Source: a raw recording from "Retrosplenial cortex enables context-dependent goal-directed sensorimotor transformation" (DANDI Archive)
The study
Thirsty head-fixed mice can lick for water within 1 s of a 3 ms deflection of one whisker, but only during one of two background noises, which alternate every 20 trials; licking after a tone is always rewarded. The authors study how context changes the flow of cortical activity from sensation to movement.

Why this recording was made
It is one of many sessions in calcium-indicator or calcium-insensitive control mice, some with laser spots; none is listed here. Awake mouse PB185 carries jRGECO1a (brighter means more population calcium; mouse line inferred). One widefield dF/F panel shows left dorsal cortex through the skull: anterior right, lateral up, midline along the bottom. Pink noise plays (whisker not rewarded). Whisker deflections: 2.9, 12.8 and 21.0 s, no lick response; other movements are not listed. Approximate positions (x, y, %): whisker S1 (36,42), whisker S2 (34,26), tongue/jaw M1 (74,52), whisker M1/M2 (70,81), retrosplenial (43,90). There are 200 frames over 29.85 s, each averaging 15 raw frames (about 0.15 s). Each pixel's 25th percentile is subtracted; grey runs from -4.2% to +14.0%. Single cells are not resolved. Blood volume also alters brightness, uncorrected here; the top right corner can flicker.

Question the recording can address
Does cortical brightness change around the whisker deflections or at other times, and if so where and when?

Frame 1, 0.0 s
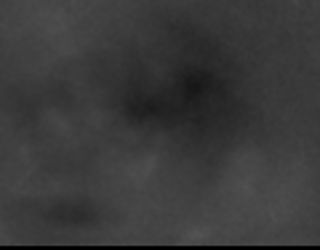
The dorsal cortex of an awake, thirsty mouse is being watched as a sheet of interacting areas. jRGECO1a in its neurons brightens when calcium enters during spiking, so each point reports the summed activity of many cells and their processes, mixed here with uncorrected blood-volume changes. In other work, a whisker deflection travels through brainstem and thalamus to the whisker areas S1 and S2 within tens of milliseconds, then on to whisker motor cortex. When the mouse decides to lick, activity also rises in tongue/jaw motor cortex. Self-generated movement and arousal can drive much of the cortex as well. Pink noise now signals that the whisker earns nothing, so the test is whether each brief deflection still evokes a sensory response, and how far it spreads without a lick.

The first deflection is 2.9 s away, and the cortex is in a low-activity state: most areas sit close to their own 25th-percentile level, with no bright focus in whisker or tongue/jaw areas. Lateral cortex between whisker S1 and tongue/jaw M1, probably other body-part somatosensory territory, dips below that level, as does a posterior medial patch. These dips could reflect reduced firing or local blood volume; one frame cannot separate them.

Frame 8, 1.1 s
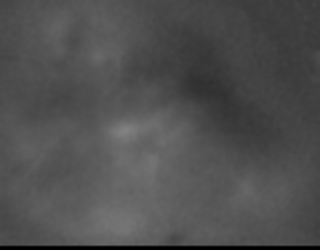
The cortex leaves its low-activity state about 1.8 s before the first deflection, so spontaneous activity or an unlisted movement, not the whisker stimulus, must be the cause. Calcium rises first in lateral cortex between whisker S1 and tongue/jaw M1, probably orofacial or forelimb somatosensory cortex: a focus appears by 0.3 s and is brighter at 0.6 s. Activity there then fades while neighbouring cortex, posterior and medial to it, brightens. By 1.1 s the strongest patch lies just medial to whisker S1, with a broader, weaker rise toward retrosplenial cortex.

This sequence looks like a travelling wave, but successive activation of separate areas is equally possible. The dip anterior to whisker S1 persists to 0.6 s, then fills in, whereas the posterior medial dip is gone by 0.3 s. A new low band crosses the former lateral focus and reaches tongue/jaw M1, giving no sign of lick-related motor activation. These local reversals within a few hundred milliseconds favour neuronal calcium over slower blood-volume changes, without excluding a contribution.

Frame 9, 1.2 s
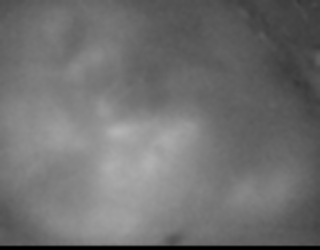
Much of the dorsal cortex is now recruited together, within one 0.15 s step and still about 1.7 s before the first deflection. jRGECO1a brightens most across cortex medial and anteromedial to whisker S1, probably limb and trunk somatosensory and parietal areas, where the earlier patch has become part of a broad active zone reaching retrosplenial cortex. Posterior, probably visual, cortex and a separate medial frontal patch near whisker M1/M2 rise in the same step. Such near-simultaneous gains in distant areas weaken the idea of one slow travelling wave and fit a shared drive, probably unlisted movement or an arousal shift acting through long-range cortical, thalamic or neuromodulatory inputs.

Whisker S1 and tongue/jaw M1 also gain calcium signal, but remain dimmer than the medial zone, so nothing singles out whisker input or lick commands. The speed favours calcium over blood volume, although sharp edges appearing at the anterolateral margin suggest that tissue motion may contribute.

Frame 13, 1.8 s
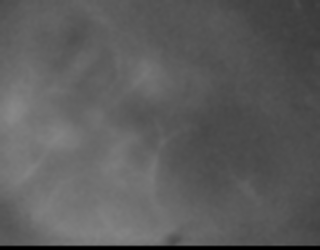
The widespread activation peaks and then collapses within about half a second, ending over a second before the first deflection. It does not end everywhere at once: medial somatosensory-parietal cortex is already losing its strongest focus at 1.4 s, just as posterior, probably visual, cortex reaches its maximum. Frontal cortex then falls further than posterior and retrosplenial cortex, which stay moderately raised at 1.8 s. This staggered order fits a brief shared drive that decays at different rates across areas, probably a short movement or arousal fluctuation.

Lateral cortex anterior to whisker S1 dips to a distinct low at 1.5 s, while medial cortex is still active, then a weak focus appears beside it by 1.8 s. Whisker S1 and tongue/jaw M1 show no separate response. The fall is plausible for reduced firing plus calcium clearance from the cytosol and indicator decay. Thin branching lines, probably vessels, now stand out against the dimmer cortex, so blood or slight motion may also contribute.

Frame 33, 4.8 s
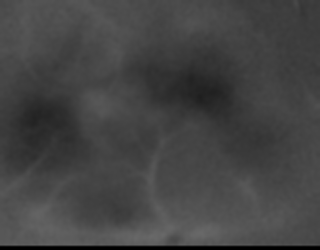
The cortex gives a brief response at its whisker area in the middle of another widespread episode, then drops into a patchy low state. Before the deflection, medial sensorimotor cortex, probably limb and trunk territory, is active again at 2.4–2.7 s with retrosplenial cortex, and posterior, probably visual, cortex carries the strongest calcium signal by 2.9 s. Both begin before the stimulus, so unlisted movement or arousal is the likelier source. At 3.0 s, just after the deflection, a compact focus appears at whisker S1; its contrast with neighbouring cortex has halved by 3.2 s. Its place, timing and brevity fit whisker input through the thalamus. S2 forms no separate focus, and a patch just anterior to it was already rising at 2.9 s.

By 3.3 s calcium jumps in lateral cortex behind tongue/jaw M1 and spreads over tongue/jaw and whisker motor areas. This frontal rise could be stimulus-related or reflect unlisted movement; one trial cannot decide, and no lick followed. Most areas fade by 3.8 s. Lows then appear in posterior and lateral cortex at 4.3 s and deepen and spread by 4.8 s. Partly matching the recently active areas, they may reflect reduced firing or delayed blood inflow absorbing light.

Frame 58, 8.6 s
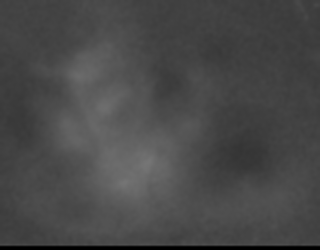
The cortex keeps changing state although no whisker moves in this interval, so the activity is internally generated or linked to unlisted movement. Areas reverse within one or two 0.15 s steps. Tongue/jaw M1 and frontal cortex fall into a deep low at 5.7 s and recover at 5.9 s, when lateral cortex anterior to whisker S1 flares into a strong focus in place of its low; that focus is gone by 6.0 s and the low returns. Posterior, probably visual, cortex brightens by 6.6 s, then drops at 6.8 s together with medial and lateral cortex; visual cortex stays low to 7.4 s. In Thy1 mice, jRGECO1a signals halve within about 110–180 ms after a response (PMC6181368), so these reversals suit synchronous pauses in firing and are too fast for blood inflow alone.

At 7.4 s retrosplenial and medial frontal cortex, including territory near whisker M1/M2, are active together, probably through a shared arousal or movement drive, and both fade by 8.0 s. Activity then regroups by 8.6 s from cortex near whisker S1/S2 to medial parietal cortex, while cortex near tongue/jaw M1 stays low. Modest whisker-area activity thus arises without a deflection, perhaps from whisking.

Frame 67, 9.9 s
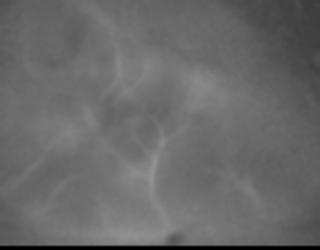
The cortex brightens almost everywhere over about a second, nearly 3 s before the next deflection, and two processes seem to overlap. The first looks neuronal: whisker-area and medial parietal activity fades, while a focus emerges by 9.0 s in lateral cortex anterior to whisker S1, which had been dimmer at 8.6 s. By 9.3 s it stretches toward tongue/jaw M1, and its brightest part then lies farther forward, weaker at 9.6 s and clearer again at 9.9 s. This is probably orofacial or forelimb sensorimotor cortex recruited during an unlisted movement. Medial parietal cortex re-engages briefly at 9.8 s, when a compact focus forms beside the medial vessel.

The second is more vascular. Branching vessels sharpen from 9.3 s and grow brighter as posterior, midline and frontal cortex rise diffusely. Less light-absorbing blood, perhaps from arousal-related constriction, could do this, though a field-wide fluorescence gain or slight motion could also expose vessels. Brightening near tongue/jaw M1 is therefore weak evidence of motor activity, and whisker S1 forms no focus.

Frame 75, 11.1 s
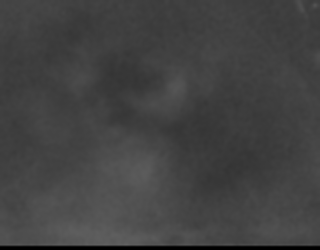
The cortex drops out of its bright state about 1.7 s before the next deflection, but a sharp burst of activity interrupts the fall. Brightness declines from about 10.2 s, and the vessel pattern fades over roughly half a second to 10.9 s, so part of the diffuse loss is probably vascular or optical. The last steps, to 10.9 and 11.1 s, are about as quick as the collapse after 1.4 s, so falling firing and indicator decay could explain much of them.

At 10.8 s medial sensorimotor and retrosplenial cortex flare within one step, and a compact calcium focus appears at whisker S1, where one appeared at 3.0 s; it lasts to 10.9 s. No deflection occurred, so whisking or self-generated whisker contact may have driven it.

Around this burst, the probable orofacial or forelimb focus behind tongue/jaw M1 peaks near 10.2 s and outlasts a low that forms just posterior to it by 10.4 s, while posterior, probably visual, cortex stays active until 10.7 s. At 11.1 s a weak crescent borders the lateral low, suggesting shifting sensorimotor activity, perhaps as an unlisted movement ends. Tongue/jaw M1 forms no separate focus.

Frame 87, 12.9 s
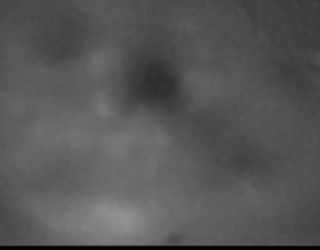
The cortex gives another localised whisker response, on top of activity already under way. Just after the 12.8 s deflection, at 12.9 s, a small calcium focus appears at whisker S1, at the site that responded at 3.0 s, where the tissue was dim at 12.6 s; another appears at about whisker S2. Recurrence at one site fits thalamic input, with S2 recruited alongside. Retrosplenial cortex makes an even larger jump in the same step, and cortex near whisker M1/M2 rises more modestly. Arousal, unlisted movement or the stimulus could recruit them; one trial cannot separate these.

In the step containing the deflection, an oblique low crosses cortex behind and at tongue/jaw M1, then partly recovers by 12.9 s. In a delayed-licking task, whisker deflection transiently suppresses orofacial cortex (PMC8285666), but a similar low arose here at 5.7 s without a stimulus, so the link is uncertain.

Earlier, lateral cortex anterior to whisker S1 peaks at 11.7 s. Activity then appears on its anterior and posterior flanks at 12.0 s and broadens by 12.3 s, while the centre dims. This resembles an outward-spreading wave, although sequential recruitment is possible. The central low is deepest at 12.9 s, probably reduced firing, perhaps with delayed blood inflow.

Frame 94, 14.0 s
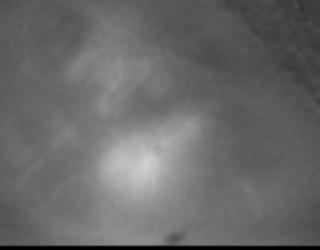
The cortex shifts from a brief response near the whisker areas to a strong, sustained activation of medial sensorimotor cortex. The small whisker S1 focus lasts to 13.2 s while most surrounding cortex dims, which modestly strengthens the case for an evoked response. The S2 focus has become indistinct and retrosplenial activity fades.

Calcium then rises in an oblique strip medial to whisker S1. Its anterior end, probably forelimb cortex, is faintly active at 13.1 s and clear by 13.5 s; the strongest activity then builds posteromedially, probably in hindlimb, trunk or parietal cortex, and is still growing at 14.0 s. This slow build-up, peaking over a second after the deflection, argues against direct whisker input and fits an unlisted limb or postural movement, possibly triggered by the stimulus.

Cortex near and lateral to whisker S1 also brightens and the central low largely fills. Tongue/jaw M1 and whisker M1/M2 form no strong focus. Sharpening vessels suggest that blood volume or motion contributes to the diffuse rise.

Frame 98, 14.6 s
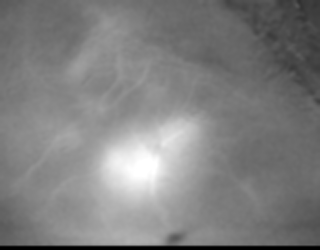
Medial sensorimotor cortex keeps strengthening its activation 1.2 to 1.8 s after the deflection, and its brightest core reaches the display ceiling of +14%, so the true peak may be hidden. The patch stays in place rather than travelling. Its two lobes, probably forelimb in front and hindlimb or trunk behind, intensify together up to 14.3 s, after which the core of the posterior lobe gains most. Sustained spiking, with calcium accumulating in the indicator, fits a prolonged limb or postural movement and its sensory feedback. Local blood inflow would normally absorb light and dim the patch, so it is unlikely to be the cause.

A separate strip posterolateral to whisker S2, perhaps auditory or neighbouring association cortex, sharpens by 14.3–14.4 s, then softens. Whisker S1 and tongue/jaw M1 form no focus, giving no support for renewed whisker drive or licking. From 14.4 s vessels sharpen as the whole field rises, so this diffuse gain is probably partly vascular or optical.

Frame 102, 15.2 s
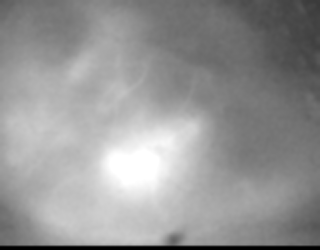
The medial sensorimotor activation enters a second surge and recruits more distant cortex, about 1.8 to 2.4 s after the deflection. The probable hindlimb or trunk lobe eases slightly at 14.7 s while posterior, probably visual, cortex brightens. The probable forelimb lobe then strengthens through 15.0 s, and by 15.2 s the posterior lobe is saturated over a wide core. This alternation between fixed lobes suggests renewed bouts of limb or postural movement rather than one decaying response.

At 15.2 s retrosplenial and medial frontal cortex, including territory near whisker M1/M2, also rise, perhaps through a shared arousal or movement drive. Tongue/jaw M1 stays comparatively dim, and whisker S1 brightens only diffusely, so nothing indicates licking or fresh whisker input. Vessels fade in this step as brightness climbs, so the new regional gains do not simply follow the vascular pattern and are probably largely calcium, though the simultaneous smoothing of the anterolateral margin suggests slight motion.

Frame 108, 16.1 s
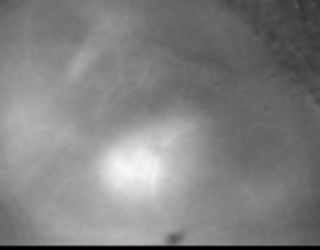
The medial sensorimotor activation reaches the crest of its second surge and begins to decay, 2.4 to 3.3 s after the deflection. The probable hindlimb or trunk lobe stays saturated through 15.5 s, then its core falls below the ceiling. The probable forelimb lobe partly recovers at 15.9 s before both weaken by 16.1 s. This uneven fall fits movement or sensory feedback subsiding, with calcium clearance and indicator decay setting part of the pace.

Posterior, probably visual, cortex produces a compact focus that emerges at 15.3 s, is clear at 15.5–15.6 s and fades by 15.9 s. Its short life favours local neuronal recruitment over blood volume. Retrosplenial and medial frontal cortex lose their gain too, as expected if the shared drive ends.

Whisker S1 falls into a dim band lateral to the still-active patch, and tongue/jaw M1 stays low, so neither renewed whisker input nor licking is apparent. The anterolateral margin sharpens during the field-wide fall, so motion may contribute to the diffuse loss.

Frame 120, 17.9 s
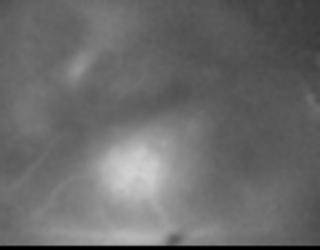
The medial sensorimotor cortex produces a third surge before subsiding, so the fall I described at 16.1 s was a pause, not the end of the activation. Both probable limb lobes strengthen by 16.6 s, when the hindlimb or trunk core again reaches the ceiling, 3.8 s after the deflection. They weaken from 17.0 s, and the forelimb lobe fades faster, leaving mainly the posterior lobe by 17.9 s. Repeated surges in fixed territory fit successive limb or postural movements, with feedback outlasting longest in the posterior lobe.

Posterior, probably visual, cortex dims while the medial lobes surge, so this drive is local rather than a shared arousal signal. A small spot just anteromedial to whisker S1 appears at 17.2 s and is gone by 17.6 s, without a deflection. The strip posterolateral to whisker S2 persists throughout, while tongue/jaw M1 stays low. Vessels sharpen during the surge, and the late field-wide dimming may be partly vascular or optical.

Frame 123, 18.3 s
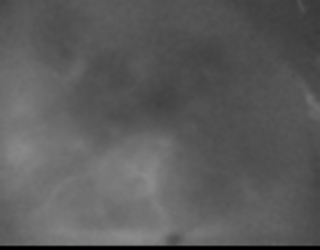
The medial sensorimotor cortex finally ends its long activation. The probable hindlimb or trunk lobe loses most of its contrast with neighbouring cortex in about 0.4 s, leaving only a weak anterior edge beside a vessel by 18.3 s. It fades in place rather than spreading, as expected if firing drops sharply and the remaining signal reflects calcium clearance and indicator decay, probably because a movement and its feedback have stopped. The strip posterolateral to whisker S2 fades over the same steps, so both may have lost a shared drive.

Posterior, probably visual, cortex instead brightens from 18.1 to 18.3 s, with a focus at its posterior edge. Activity is therefore redistributed, not simply switched off, and a purely field-wide optical loss cannot explain it. A round dark patch in posterior cortex at 18.0 s lasts one frame, too briefly for blood volume. Because it is confined to one small territory and resembles other regional lows, it may be a very short local pause in firing, though a single frame cannot exclude an optical cause. Whisker S1 and lateral cortex in front of it dim further, and tongue/jaw M1 stays low, nearly 3 s before the next deflection.

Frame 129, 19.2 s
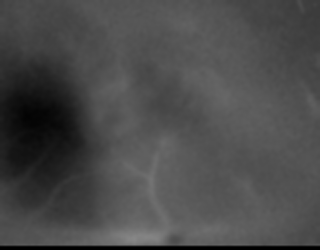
Posterior, probably visual, cortex goes from active to a deep low in about half a second, still 1.8 s before the next deflection. Its two foci weaken by 18.6 s as a separate low forms in posterior retrosplenial cortex. That low shifts or is succeeded posteriorly at 18.8 s, when a new one opens in visual territory. The retrosplenial low largely fills by 18.9 s, while the visual one expands and deepens until its core nears the display floor at 19.2 s.

This resembles a synchronous loss of firing after activity, with indicator decay shaping the fall. Vessels stay in place and dim less than the surrounding tissue, arguing against motion or a simple shadow; blood inflow could contribute.

Cortex behind tongue/jaw M1 brightens slightly, so the silencing is regional. Whisker S1 shows no sustained focus.

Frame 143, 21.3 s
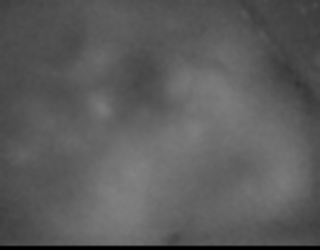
The third deflection evokes a whisker response at the site that answered the first two. Compact calcium foci appear at whisker S1 and at about S2 by 21.2 s, in the first step after the 21.0 s deflection; at 21.3 s S1 is still strong while S2 has weakened. The S1 focus was absent at 21.0 s. Three deflections followed by a focus at one place make chance activity unlikely, although the same site also lit at 10.8 s without a deflection. Cortex near whisker M1/M2 rises in the same step, as expected if whisker signals reach motor cortex. Retrosplenial and medial parietal cortex rise broadly too, perhaps through arousal, movement or stimulus-driven recruitment. By 21.3 s tongue/jaw M1 joins without a separate focus; a sharper anterolateral margin suggests some motion.

Earlier, the visual low deepens to 19.5 s but is gone by 20.0 s, giving way to small foci. Such rapid recovery favours ended neuronal silence over blood inflow, though vessels fade with it, so optics may contribute. Probable orofacial or forelimb cortex behind tongue/jaw M1 activates from 19.5 s, lapses at 20.4–20.6 s and brightens again by 21.0 s, so part of the later frontal activity probably began independently of the whisker.

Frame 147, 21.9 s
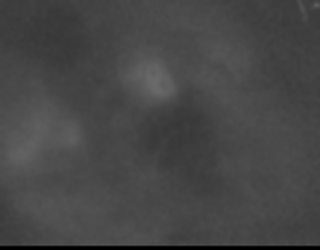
The probable whisker response ends quickly, while the broader activation peaks about 0.5 s after the deflection and then collapses. The whisker S1 focus weakens by 21.5 s as a small spot appears anteromedial to it, and both have nearly gone by 21.6 s, as expected for brief input. Calcium meanwhile peaks in an oblique frontal band that includes cortex at tongue/jaw M1, and in retrosplenial cortex. Because no lick followed, the frontal activity could reflect another orofacial or limb movement, or a motor plan not carried out; it does not by itself report licking.

As the frontal band fades, activity regroups in probable orofacial or forelimb cortex anterior to whisker S1, with a focus emerging at 21.8 s and strengthening by 21.9 s where a low had been. This resembles a posterior spread, though sequential recruitment is possible. Posterior, probably visual, cortex also stays active, while a low opens medial to the new focus. The anterolateral margin vanishes at 21.6 s, so motion probably exaggerates the diffuse loss.

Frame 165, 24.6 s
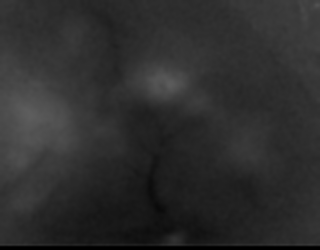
The lateral and frontal cortex falls into a deep low 1.4 to 2.3 s after the deflection, while posterior, probably visual, cortex surges. The lateral focus gives way by 22.4 s to an arc near whisker S1 and a patch farther forward, with a low opening between them. By 22.8 s that low reaches the display floor and extends to tongue/jaw M1, just as visual activity peaks. These opposite changes rule out a purely field-wide optical cause. Most of the low refills between 23.3 and 23.6 s, which favours synchronous silence ending in renewed firing over blood inflow alone.

A focus anterior to whisker S1 appears by 23.9 s, with smaller ones near S1 and S2 at 24.0 s. All have faded by 24.3 s; the anterior one flares again at 24.5–24.6 s, almost where activity stood at 21.9 s. Probable orofacial or forelimb cortex is therefore re-engaged without a whisker deflection, in short bouts.

A medial vessel darkens from 23.3 s and medial cortex dims by 24.6 s, plausibly delayed blood inflow after the earlier activation.

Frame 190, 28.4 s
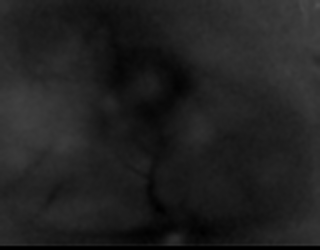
The probable orofacial or forelimb cortex anterior to whisker S1 fires in repeated short bouts without a deflection, then falls silent. Its focus flares at 24.8 s, then activity moves forward to peak behind tongue/jaw M1 at 25.2 s, with a broad frontal rise and a low opening just anterior to whisker S1. From 25.8 s the lateral focus returns and flickers: it is strong at 26.1 s, nearly lost at 26.3 s and strong again at 26.4 s, with further flares nearby and farther forward at 26.7 and 27.0 s. A fainter spot just medial to tongue/jaw M1 joins at 26.4 s, and a patch near auditory cortex at 26.6 s. Such repeated co-activation would fit linked sensory and motor areas during rhythmic unlisted movement, but sampling is too coarse to give a rhythm and licking is not shown.

The lateral and frontal foci have faded by 27.2 s. At 27.8 s the lateral site reaches the display floor, while a second low forms somewhat medial to the former frontal spot. These paired lows suggest coordinated silence, although the whole field is also sinking slowly as vessels stay dark, probably from blood inflow, which exaggerates their depth. By 28.4 s the frontal low has largely filled and weak signal returns within the lateral one, so firing is probably resuming locally.

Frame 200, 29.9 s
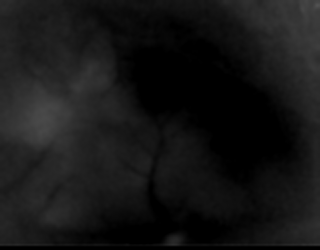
Frontal and lateral cortex alternate between deep lows and partial recovery, ending with both depressed together, nearly 9 s after the last deflection. A low engulfs tongue/jaw M1 by 28.7 s, while the lateral site anterior to whisker S1 has refilled; that site is low again from 28.8 s. The frontal low largely clears by 29.1 s, yet by 29.9 s one floor-level band joins both territories as posterior, probably visual, cortex and a strip near S2 brighten. This resembles 22.8 s. Such rapid, opposite changes favour coordinated pauses in firing over blood inflow alone, perhaps spontaneous alternation between active and silent states. The whole field now sits well below its level at 21 s, with vessels dark, so slow blood inflow probably pushes these lows to the floor.

A compact focus flashes at 28.7 s, slightly anterolateral to the whisker S1 site that lit after all three deflections, and another farther anterior at 29.4 s, each gone by the next frame shown. Retrosplenial cortex brightens briefly between them. Neither repeats the response at that site, so they do not weaken the case for an evoked response; they show only that neighbouring cortex also produces brief foci by itself.

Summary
The dorsal cortex of this awake mouse behaves as a set of linked areas that keep switching between active and quiet states. jRGECO1a reports their pooled calcium, mixed with uncorrected blood-volume and possible motion effects. From a low state at 0.0 s, a shared drive recruited much of the cortex at 1.2–1.4 s, before any deflection. Medial and visual cortex were active again at 2.4–2.9 s, and the 2.9 s deflection was followed by a brief whisker S1 focus and then a frontal rise. Activity then moved among areas, often reversing within 0.15–0.3 s, until a diffuse, partly vascular or optical rise at 9–11 s.

After the 12.8 s deflection, foci appeared at whisker S1 and S2. Medial sensorimotor cortex, probably limb and trunk territory, then activated in three surges from about 13.5 to 18 s, reaching the display ceiling by 14.6 s. Visual cortex fell to a deep low at 19.2–19.5 s and recovered by 20.0 s. After the 21.0 s deflection, whisker foci and a broad frontal rise lasted about half a second. Frontal and lateral cortex then alternated between short bouts and deep lows while the whole field slowly dimmed, ending low at 29.9 s.

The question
Yes: cortical brightness changes around the deflections, but the largest changes come at other times. After each deflection a compact focus appeared at the same point in whisker S1, at 3.0, 12.9 and 21.2 s, and was brief. The strongest local contrast at that point in the whole clip followed the first and third deflections, and in another session of this mouse the same point lit just after a deflection. An evoked S1 response is therefore well supported, although the point also lit at 10.8–10.9 s without a deflection. S2 formed a focus after the second and third deflections only. Cortex near whisker M1/M2 rose clearly at 21.2 s and modestly at 12.9 s. Tongue/jaw M1 joined broad frontal rises 0.3–0.5 s after the first and third deflections, without a lick.

The larger changes were the widespread rise at 1.2–1.4 s, the medial surges, the visual low (19.2–19.5 s) and the late frontolateral lows (22.8 and 29.9 s). The medial surges began 0.7 s after the second deflection, so the stimulus might have triggered them. Three trials in one context cannot show a context effect.

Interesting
1. Medial sensorimotor cortex surged three times in fixed territory for over 4 s, after a weaker activation of much the same territory at 2.4–2.7 s. This could reflect limb or postural movements and their feedback. I am confident of the activation, but only moderately of its cause. Synchronised body video would test it, with touch mapping to identify the two lobes.

2. Visual cortex (19.2 s) and frontolateral cortex (22.8 and 29.9 s) fell into regional lows while other areas stayed active, sometimes recovering within about a second. Some lows lasted one or two frames (5.7 and 12.8 s). These may be local pauses in firing during wakefulness. I am moderately sure they are partly neuronal, because they reverse faster than blood volume should. Electrode recordings, with haemodynamic correction and calcium-insensitive control mice, would test this.

3. A branching medial vessel is brighter than its surroundings at 14.6 and 19.2 s but dark from about 23.3 s to the end, while the whole field sinks by several percent. More light-absorbing blood, perhaps delayed inflow after the long activation or an arousal change, would explain both; the vessels hardly shift, so sideways motion is unlikely, but focus is not excluded. I am sure of the reversal, less so of its cause. Reflectance imaging with pupil and motion tracking would separate these.

